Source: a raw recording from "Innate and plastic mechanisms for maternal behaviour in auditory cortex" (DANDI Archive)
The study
The authors image calcium in excitatory or inhibitory neurons of the auditory cortex of female mice while playing tones, pup distress calls or altered calls. They ask how much of the cortex's sensitivity to pup calls is innate, and how experience with pups and oxytocin shape it.

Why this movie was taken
Virgin female NV50 (C57BL/6) was co-housed with a mother and litter and tested for pup retrieval every 12 h; the listed stages are 24 h before (naive), first retrieval and 24 h after. This is the first-retrieval stage. Pitch-shifted versions of a pup call were played; the file name suggests prototypical call 71b shifted by 3, 6 and 9 'st' (probably semitones). Sound times are not stored. In vivo two-photon imaging, one grey panel: a calcium indicator (not named) in excitatory neurons, brighter as calcium rises with firing. Frames are 0.256 s apart, for 59.14 s, from raw frames 226-459 of 980. A 3-frame running mean (0.8 s) and slight spatial smoothing blur brief events. No correction for motion or bleaching, so movement or focus shifts can also change brightness. Fixed contrast; scale not recorded; orientation uncertain. The excerpt was not chosen for its content and may be uneventful.

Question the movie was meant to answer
Do excitatory neurons change in brightness during the period when pitch-shifted calls were played, and if so which cells, when and for how long?

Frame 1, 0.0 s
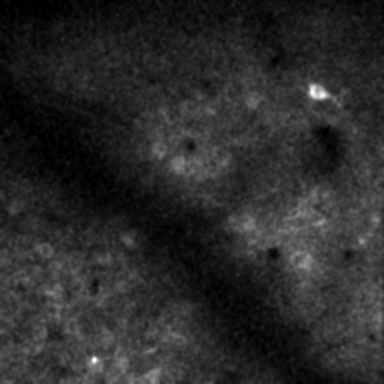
These are excitatory neurons of the auditory cortex in a virgin mouse that has just begun retrieving pups, lying in a felt of their own dendrites and axons. When sound-driven input makes such a neuron spike, calcium enters through voltage-gated channels and the indicator brightens within a fraction of a second. It then fades more slowly, typically over a second or so, as pumps and buffers clear the calcium. Playing a pup call at shifted pitches asks how far from the prototype a call can stray and still drive these cells, a tuning that co-housing may be reshaping through oxytocin and local inhibition.

At the start most of the population looks quiet: a few somata stand out only faintly from the neuropil, some as rings, as expected when indicator is kept out of the nucleus. One neuron is far brighter, its soma and a tapering process both filled. It may be firing, but a single frame cannot separate that from heavy indicator expression or poor health with chronically high calcium; a fall back to baseline would favour firing. The broad unlabelled band is probably the shadow of a surface vessel, and the small round gaps are probably vessels cut across, supplying this tissue.

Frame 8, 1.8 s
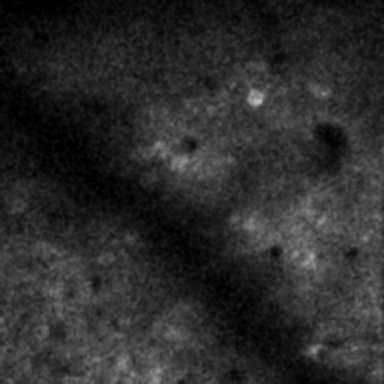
A second excitatory neuron has probably just fired. Its soma was faint through 1.3 s, then brightened at 1.5 s and further by 1.8 s while nearby cells held steady. That abrupt, single-cell rise is what a spike burst opening calcium channels would produce; whether a shifted call drove it cannot be told without sound times.

The neuron that began brightest has fallen smoothly to about a third of its starting level by 1.3 s, losing half in roughly 0.8 s. Pumps and buffers clearing calcium after earlier firing would give this time course, which argues against fixed overexpression or chronically high calcium. The neuropil pattern around it holds and the vessel gaps keep their size. Its process and a distant bright speck fade on much the same course, so both may have been active just before the excerpt began. The field's fine texture does change a little in this first second, so a small shift of depth may add to the fade.

Beside the vessel shadow, a soma and a long thin process brighten together from about 0.8–1.0 s. Calcium filling a soma and its dendrite would look like this, but the texture right around them changes too, so firing is uncertain here.

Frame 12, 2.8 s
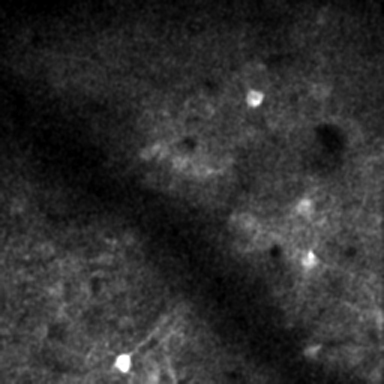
Several excitatory neurons fire almost together. Across the vessel shadow from the others, a soma is not visible as a distinct cell at 2.3 s, shows as a ring at 2.6 s and is intensely bright by 2.8 s. Its fine processes brighten in step with it while the surrounding neuropil keeps its pattern, so spikes opening calcium channels in soma and dendrites explain it better than a change of depth. The two neurons near the small vessels climb from about 2.0 s, the lower one further. The neuron that fired at 1.5 s dips slightly, then is brighter at 2.8 s, probably from a second burst.

The neuropil itself brightens by about a tenth on both sides of the shadow, and this glow partly fills the small vessel gaps. Synchronous activity in many axons and dendrites would do that, though the shadow brightens too, so some of it may be scattered light or a change in overall signal. A call could drive such a volley, but so could spontaneous activity or arousal: the tissue slips sideways near 2.0 s, by less than a tenth of a soma's width, so the mouse may have moved. The soma and thin process beside the shadow begin to fade.

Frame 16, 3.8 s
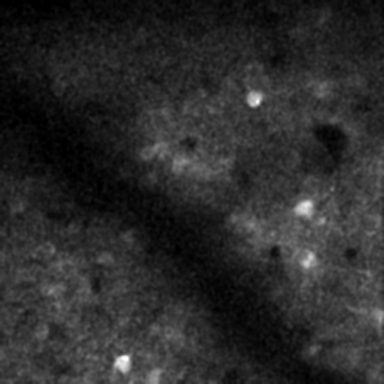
The excitatory neurons now part ways as their bursts end at different times. Across the vessel shadow, the neuron that appeared at 2.6–2.8 s loses its processes first, to about a quarter of their peak by 3.6 s, while its soma stays near its peak until then and only begins to dim by 3.8 s. The neuropil around it keeps its pattern, so thin dendrites clearing calcium sooner than the soma is likelier than the cell slipping out of the plane.

Of the two neurons near the small vessels, the upper one peaks near 3.3 s and stays bright, with a thin curved neurite, probably its own dendrite, showing briefly below it. The lower one peaks near 2.8–3.1 s and then dims to a rounder, patchy profile as calcium falls. The isolated neuron near the large vessel peaks around 3.1–3.3 s and fades by 3.8 s in place, a good calcium transient. At the tissue edge beyond the lower neuron, another body and a thin neurite light up at about 2.8–3.6 s, so it probably joined the same volley. The neuropil glow subsides over the same second, which lets the vessel gaps look darker again.

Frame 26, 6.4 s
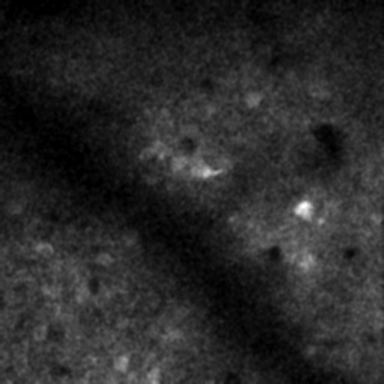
Calcium is falling back in several excitatory neurons while others fire. The isolated neuron near the large vessel and the bright one across the shadow both dim smoothly, mostly by about 5.4 s, then level off faintly with their somata still visible. Clearance after earlier firing fits this decline. The lower neuron near the small vessels also fades.

Its upper neighbour dips until 4.6 s, brightens by 5.1 s, and is still bright at 6.4 s. A plateau lasting over a second suggests repeated spiking rather than one burst. Across the shadow, a soma beside a small vessel rises by 4.4 s, peaks at 4.9 s and is nearly gone by 5.9 s, a brief transient of about a second. Another soma farther out across the shadow starts to rise at about 5.2 s.

At 6.1–6.4 s a different neuron, lying just below the solitary small vessel, switches on: a narrow soma with a tapering process brightens about fivefold within half a second. The neuropil around it keeps its pattern, so a fresh burst filling soma and dendrite is the likely cause.

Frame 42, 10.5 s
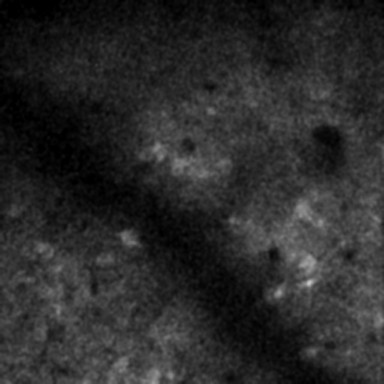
Calcium is draining from the upper neuron near the small vessels as its sustained firing tapers off. Its soma dims gradually from 6.4 to 9.7 s in place, while the nearby vessel gaps barely change. A fall this slow, over more than 3 s, suggests sparse continuing spikes rather than clearance alone. The neuron with the tapering process below the solitary vessel peaks at 6.7 s and drops below half by about 7.5 s, a brief transient after a single burst.

Across the shadow, one soma brightens by 7.2 s, peaks near 8 s and is weaker by 10.5 s, a plausible transient of two to three seconds.

Between 10.0 and 10.5 s several structures brighten within about one frame of each other: two bright bodies below the lower neuron, one of them elongated like a process, the soma at the far edge of the shadow, and the body at the tissue edge. The lower neuron brightens a little as well. The two bodies may belong to one cell. The neuropil pattern here is unchanged, so near-synchronous firing from shared input is the likelier reading, though the missing sound times leave its source open.

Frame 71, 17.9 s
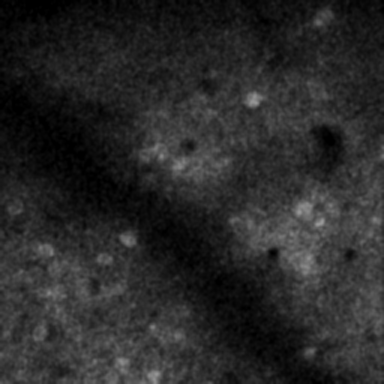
A single excitatory neuron near the large vessel fires a strong, sustained burst, the clearest response so far. Its soma is barely distinct at 10.5 s, bright by 11.8 s, and near the top of the display until about 14.3 s, with a short process showing near 13.1 s. It falls steeply by 15.4 s, rebounds weakly near 16.9 s and stays modestly raised to 17.9 s. A plateau lasting over two seconds suggests repeated spikes, and the rebound suggests a few more later on. Nearby neurons do not rise with it and the neuropil around it keeps its pattern, which favours firing.

The structures that lit together at 10.4 s then clear at their own rates. The elongated body below the lower neuron is near baseline by 13.1 s, with a small rebound at 13.8 s, while its neighbour lasts until about 14.8 s and the soma at the edge of the shadow dims more slowly still. The neuron that was brightest at the start of the movie shows a faint ring near 15.1 s, so it is still in the plane and mostly silent.

By 17.9 s the shadow-edge soma and the upper neuron near the paired vessels are beginning to rise again. Fresh firing is likelier than a focus shift, since the fine texture does not change.

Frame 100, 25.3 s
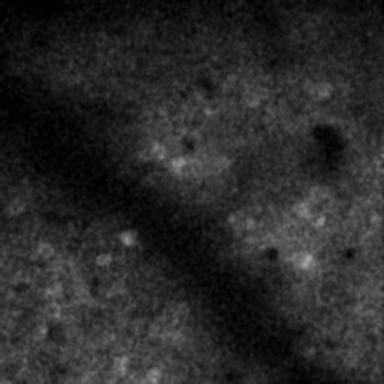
The upper neuron near the paired small vessels fires a strong burst and starts a staggered sequence in several excitatory cells. Its soma jumps at 18.0–18.4 s and thin processes light up all around it, as expected when back-propagating spikes open calcium channels in its dendrites. The processes lose more than half of their signal by 19.2 s and most of it by 20.0 s, while the soma fades over about 3–4 s.

The soma at the far edge of the shadow follows at about 18.8 s. The lower neuron peaks near 20.0–20.2 s, with a faint neurite, and falls to half within a second. A soma beside the solitary small vessel peaks near 21.2 s, together with one across the shadow. The shadow-edge soma dips at about 21.0 s, rises again by 21.8 s and fades slowly, suggesting two rounds of spiking. The soma with the thin process beside the shadow then brightens at 22.3–22.8 s, soma and process together, and fades over about two seconds like a calcium transient.

These cells peak at different times beside stable vessel gaps and an unchanged neuropil pattern, which a focus shift would not produce. Successive calls could recruit differently tuned cells, but spontaneous firing fits equally well.

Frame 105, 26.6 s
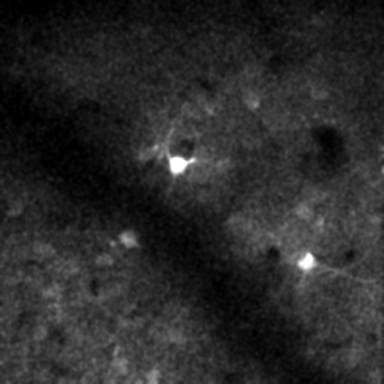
Two excitatory neurons, one beside the solitary small vessel and the lower one near the paired vessels, fire strong bursts together. Both rise clearly at 26.1 s, and by 26.6 s they are the brightest cells in view, while most other somata stay level or fade.

Their dendrites fill with them. Short stout processes spread from the solitary-vessel neuron, one curving along the vessel, and a long thin neurite extends from the lower neuron, each brightening over the same half second as its soma. Back-propagating spikes opening dendritic calcium channels would do this. The vessel gaps do not widen and the neuropil pattern around both cells is unchanged, so a change of focus is an unlikely cause. A few beads beside the shadow-edge soma also flash at 25.9–26.6 s, probably varicosities or spines on an active neurite.

The near-simultaneous start in two separated neurons suggests shared input. A call could supply it, but one coincidence without sound times cannot show that.

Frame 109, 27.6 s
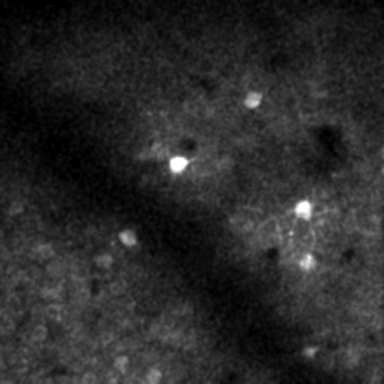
The upper neuron near the paired small vessels fires a strong burst here. Its soma is faint until 26.9 s, rises slightly at 27.1 s and steeply to 27.6 s, while fine neurites appear around it in the same places as in its burst at 18.4 s. They are therefore probably its own dendrites, loaded with calcium by back-propagating spikes. The paired vessel gaps barely change.

The two neurons that fired at 26.1 s begin to recover. The lower neuron's long neurite loses most of its signal by 27.6 s while its soma drops only to about two-thirds, and the solitary-vessel neuron's processes fade while its soma stays intensely bright. Thin dendrites clearing calcium before the soma would give this order in both cells.

The isolated neuron near the large vessel brightens by 27.1 s and then plateaus, and the soma with the thin process beside the shadow rises at the same time. With the upper neuron following about 0.3 s later, these rises could share an input, though the temporal averaging blurs short lags.

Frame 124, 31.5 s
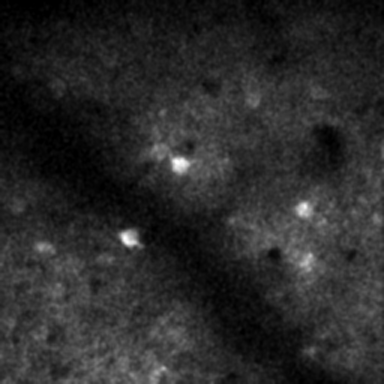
Calcium drains from several excitatory neurons after their bursts, and then two of them fire again together. The neuron beside the solitary vessel stays intensely bright until about 29.5 s, then dims to 30.7 s beside a stable vessel gap. That is the decay expected as pumps clear calcium after firing. The upper neuron near the paired vessels also declines, with a brief rebound near 30.2 s that suggests a few more spikes. Its surrounding neurites are mostly gone by about 29.2 s while the soma is still bright, as in its previous burst. The isolated neuron near the large vessel fades by 28.9 s and stays faint.

Across the shadow, the soma that was active near 8 s brightens again from 29.1 s and is still raised at the end, another transient of two seconds or more.

The shadow-edge soma peaks weakly near 28.5 s, dims to 30.7 s, then brightens sharply by 31.5 s along with a short process. The solitary-vessel neuron starts to rise in the same half second. Two cells on opposite sides of the shadow recovering together suggests shared drive.

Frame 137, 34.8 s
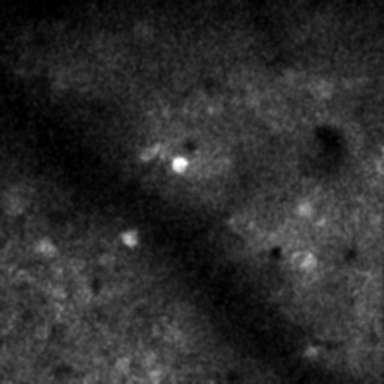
The neuron beside the solitary vessel and the shadow-edge soma both fire sustained bouts. The first brightens further by 32.0 s and stays intense until about 34.3 s, with its processes showing again at first; it ends slightly smaller and rounder but still bright. The shadow-edge soma holds near the top of the display until about 34.0 s, then drops steeply by 34.8 s. Plateaus of over two seconds outlast a typical single-burst transient, so repeated spiking is likely in both. The near-ceiling display could hide an earlier start to the decline. The upper neuron near the paired vessels clears calcium over the same seconds.

Across the shadow, a patch of beaded neurites lights up from about 31.7 s and fades over two to three seconds, probably dendrites of an active neuron whose soma lies outside the plane. The lower neuron rises modestly to about 33.8 s and ends as a patchy ring, as a cut through an indicator-poor nucleus would look. The soma with the thin process beside the shadow brightens from 33.4 s to about 34.2 s, soma and process together. The tissue slips sideways slightly near 34.5 s, by a small fraction of a soma's width, which is too little to explain these selective rises.

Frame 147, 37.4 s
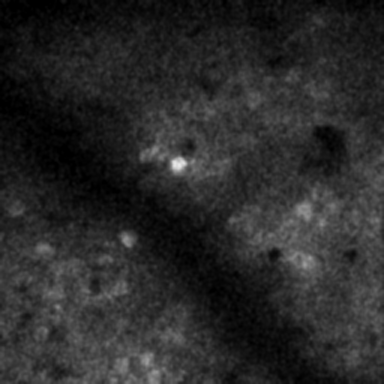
The neuron beside the solitary vessel ends its bout and fires again, while the shadow-edge soma keeps clearing calcium. The first dims clearly by 36.1 s, rebounds to intense brightness at 36.6–36.9 s and weakens by 37.4 s. A pause followed by a new burst fits, since no other soma rebounds as strongly with it. Short processes brighten again around it at the peak, as they did in its earlier bursts.

The shadow-edge soma declines slowly and keeps its compact outline, which favours clearance, perhaps prolonged by sparse spikes.

Near 35 s the neuropil brightens by just under a tenth on both sides of the shadow, and several somata rise weakly with it: a ring beside a small vessel across the shadow, which lasts only about a second, another on the vessel's other side, and one near the large vessel. The fine texture is unusually steady at this moment, so a weak shared volley is likelier than movement. The patch of beaded neurites across the shadow lights again near 36.9 s. Two beads beside the shadow-edge soma flash at 35.8–36.6 s, as they did near 26.4 s; varicosities or spines on the same active neurite could do this.

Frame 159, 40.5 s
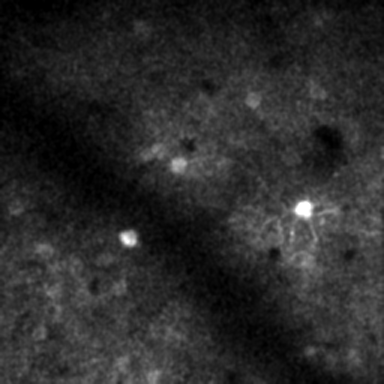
The upper neuron near the paired vessels fires another strong burst. Its soma stays moderate through 39.4 s, after a smaller rise near 38 s, then brightens at 39.9 s and is intense by 40.5 s, as several thin processes light up around it. The paired vessel gaps and the lower neuron's ring barely change, so back-propagating spikes opening dendritic calcium channels explain this better than movement. The same branches lit in its bursts at 18.4 and 27.6 s, which identifies them as its own dendrites. With the soma near the display ceiling each time, these bursts cannot be ranked by size.

The shadow-edge soma also fires again, probably repeatedly. It is dim through 38.4 s, jumps by 38.9 s and remains bright to 40.5 s, about a second ahead of the upper neuron's rise, so the two were not recruited together. Meanwhile the solitary-vessel neuron clears calcium to a lower level by about 38.4 s.

Across the shadow, a soma beside a small vessel brightens sharply at 37.9–38.4 s together with thin processes, then falls below half by about 39.2 s. The neuropil around it keeps its pattern, so a brief burst is the likely cause.

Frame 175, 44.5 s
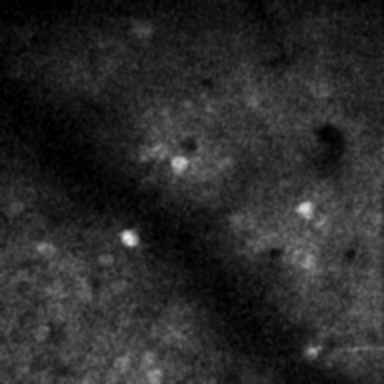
Calcium is draining from the upper neuron near the paired vessels after its burst. Its fine processes lose more than half of their signal by 41.5 s and are nearly gone by 42.2 s, while the soma stays intense until about 42.5 s and then dims through 44.5 s beside steady vessel gaps. Thin dendrites have more membrane per volume, so their pumps probably clear calcium sooner than the soma's; in layer 5 cells of mouse visual cortex, calcium events also decay more slowly in the soma than in the dendrites (PMC6974354). The soma's display is near its ceiling, so its decline may have begun earlier.

The isolated neuron near the large vessel gives a small transient near 41.3 s. The shadow-edge soma dips slightly at about 41.5 s, brightens by 42.5 s and then only begins to fade, probably after further spiking.

Across the shadow, the patch of neurites with bright beads lights again by 42.2 s. Its brightest beads fade by 43.0 s, while a diffuse glow lasts to about 44 s. It also lit near 32 and 37 s, and nearby somata hardly change, so a neuron whose soma lies outside the plane has probably fired again.

At 44.2–44.5 s the soma beside the shadow brightens together with its long thin process, while the tissue around it keeps its pattern. A burst filling soma and dendrite is likely.

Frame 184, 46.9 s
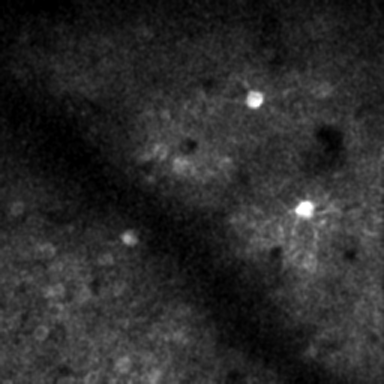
Two excitatory neurons fire bursts almost together: the upper neuron near the paired vessels and the isolated one near the large vessel. At 46.1 s the isolated soma is low and the upper one moderate; both are clearly brighter by 46.6 s and intense by 46.9 s. The vessel gaps barely change over that rise and other bright somata do not join in, so selective calcium entry fits better than movement. The tissue does slip sideways near 45.8 s, but by less than a tenth of a soma's width. Fine processes radiate from the upper neuron for a fourth time with a bright soma, along the same branches as at 18.4, 27.6 and 40.5 s, which supports back-propagating spikes in its own dendrites. The isolated neuron also shows a short process. Near-simultaneous onset could reflect shared input, perhaps a call, but the temporal averaging hides short lags and coincidence remains possible.

Before this, the upper neuron had been dimming steadily to 46.1 s. The shadow-edge and solitary-vessel somata fade throughout, consistent with clearance. The soma with the thin process beside the shadow peaks at 44.8 s, loses its process by about 45.6 s and falls below half by 46.3 s, the dendrite again clearing ahead of the soma.

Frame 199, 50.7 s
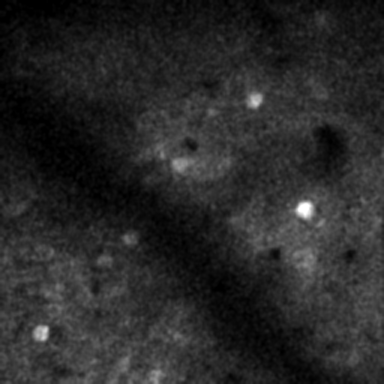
Calcium is draining from the isolated neuron near the large vessel, while the upper neuron near the paired vessels stays high, so the two that rose together now diverge. The isolated soma holds near the display ceiling until about 49.2 s, then dims through 50.7 s in place. The upper neuron's fine processes are largely gone by 48.4 s, as after its earlier bursts, yet its soma remains intense, probably through further spiking or slow clearance. With its display near the ceiling, a partial decline could be hidden. Shared input at onset remains possible, but it did not produce matched firing afterwards.

Other neurons fire in turn. A soma just beyond the solitary-vessel neuron brightens to a peak at 49.2–49.4 s and is nearly gone by 50.7 s, while the vessel gap barely changes; the solitary-vessel neuron itself rises slightly at the same time. Across the shadow, a soma at the edge of the field climbs from 48.4 s to a peak at 49.7 s. There too, a faint ring-shaped soma brightens fourfold between 49.9 and 50.7 s. The neuropil around it keeps its pattern, so calcium entry is the likely cause. The shadow-edge soma keeps fading, consistent with clearance.

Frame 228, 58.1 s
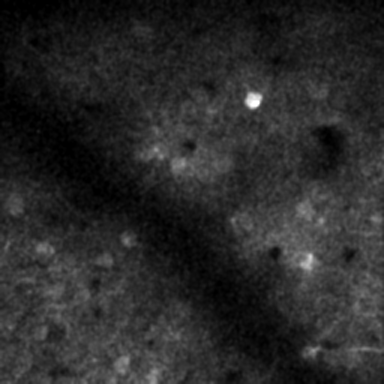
The isolated neuron near the large vessel fires two more bouts, with calcium clearing in between. Its soma rebounds at about 51.1 s, stays intense until 52.7 s, and fades in place to a faint disc by about 55.8 s. It rises again at 57.2 s and is intense at 58.1 s with the same compact outline. Bouts starting near 46.6, 51.1 and 57.2 s could follow repeated calls, but a few spontaneous bursts could be spaced this way too. The shadow-edge soma also rises at about 51.6 s and is dimmer by 53.3 s. Shared input is possible, but it does not join at 57–58 s.

The upper neuron near the paired vessels declines steadily to a faint soma beside stable gaps. A fall lasting over 5 s suggests sparse spikes prolonging clearance. The soma across the shadow, bright at 50.7 s, peaks near 51 s and falls below half by 52.2 s, as a brief transient would.

From about 57.7 s the lower neuron brightens in patches, while the soma with the thin process beside the shadow rises sharply, process and soma together. The vessel gaps and neuropil pattern around both are unchanged, so the two have probably fired nearly together.

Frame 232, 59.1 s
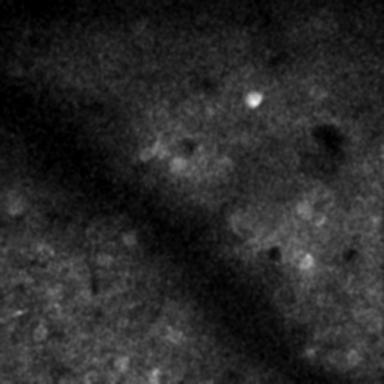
Calcium is just starting to clear from the isolated neuron near the large vessel. Its soma stays intense until about 58.6 s, then dims slightly by 59.1 s with the same compact outline. The excerpt ends too early to show the full decay.

The other two recent risers also fall. The soma beside the shadow drops to about half by 59.1 s and its thin process is mostly gone, the dendrite again clearing ahead of the soma. The lower neuron dims and its patches give way to a ring, probably a cut through its indicator-poor nucleus. A brief burst followed by clearance fits both. Across the shadow, a vessel gap looks longer in the last frame and a short neurite brightens; a slight change of depth there cannot be excluded, but the surrounding texture is steady.

Over the minute, a number of excitatory neurons fired in separate bouts, mostly lasting one to several seconds, some lighting their dendrites. The isolated neuron and the upper neuron near the paired vessels are the clearest. Without sound times, call-driven and spontaneous firing cannot be separated.

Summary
Excitatory neurons of the auditory cortex admit calcium when they spike, and the indicator brightens until pumps and buffers clear it. Here about twenty cells or processes brightened in separate bouts, from about a second to several seconds, while most somata stayed near the neuropil level. Near 2.6–2.8 s several neurons and the neuropil rose together, and near 10.4 s several structures did so within one frame. The isolated neuron near the large vessel fired strongly from 11.6 s. Between 18 and 23 s cells fired in a staggered order. The neuron beside the solitary vessel fired from 26.2 s, with the lower neuron, and was bright in repeated bouts until about 37 s. The upper neuron near the paired vessels lit up with its dendrites at 18.4, 27.6, 40.5 and 46.9 s. The soma at the shadow's edge had sustained bouts from 31.4 and 38.8 s. The isolated neuron rose with the upper one at 46.6 s, then again at 51.1 and 57.2 s. By 59.1 s most somata were faint again, the isolated neuron excepted, as expected if calcium had cleared. The tissue slipped sideways by less than a tenth of a soma's width, and its fine texture hardly changed, so movement explains little apart from possible effects in the first two seconds and near 46 s.

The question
Partly. Some excitatory neurons do change brightness in ways that reflect firing. The strongest are the upper neuron near the paired vessels (rises near 2.9, 5.0, 18.0, 27.3, 39.8 and 46.5 s, lasting about 1–7 s), the isolated neuron near the large vessel (2.7, 11.6, 46.6, 51.1 and 57.2 s, about 1–3 s each, the last cut off), the solitary-vessel neuron (20.9, 26.2, 31.4 and 36.5 s) and the shadow-edge soma (10.4, 18.8, 31.4 and 38.8 s). The lower neuron (2.4, 19.6, 26.0 s) and several cells with one brief transient (for example at 4.2, 6.3, 38.0, 48.8 and 50.3 s) also fired. The soma with the thin process rose repeatedly with its process, so it too is probably active, except perhaps at 1 s. Rises cluster in time more than independent cells would, but no regular rhythm is established. The movie cannot show whether calls, or which pitch shift, drove any response, because sound times are missing.

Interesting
1. The upper neuron's dendrites brightened with its soma four times, along the same branches, and faded within about 1–2 s while the soma stayed bright. Several other cells showed the same order. Back-propagating spikes with faster dendritic clearance could explain this; slower somatic decay is also reported in layer 5 cells of visual cortex (PMC6974354). I am fairly confident of the pattern, less so of the mechanism, because a near-ceiling soma display could hide earlier decay. Fast unsaturated imaging of one sparsely labelled cell would test it.

2. The upper and isolated neurons rose within about 0.3 s of each other near 27 and 46.6 s, then diverged after the second: one faded by 50.7 s while the other stayed high. They may share an input but differ in recurrent drive or inhibition. Confidence is low, because each also fired strongly without the other. Repeated calls with logged times, and trial-by-trial correlations including silent periods, would test it.

3. The neuron brightest at 0 s dimmed within 1.5 s and never fired strongly again, although a faint ring showed in its place near 15 s. It is therefore probably in the plane and fires rarely, with moderate confidence. A longer recording with a calcium-independent structural label would test it.

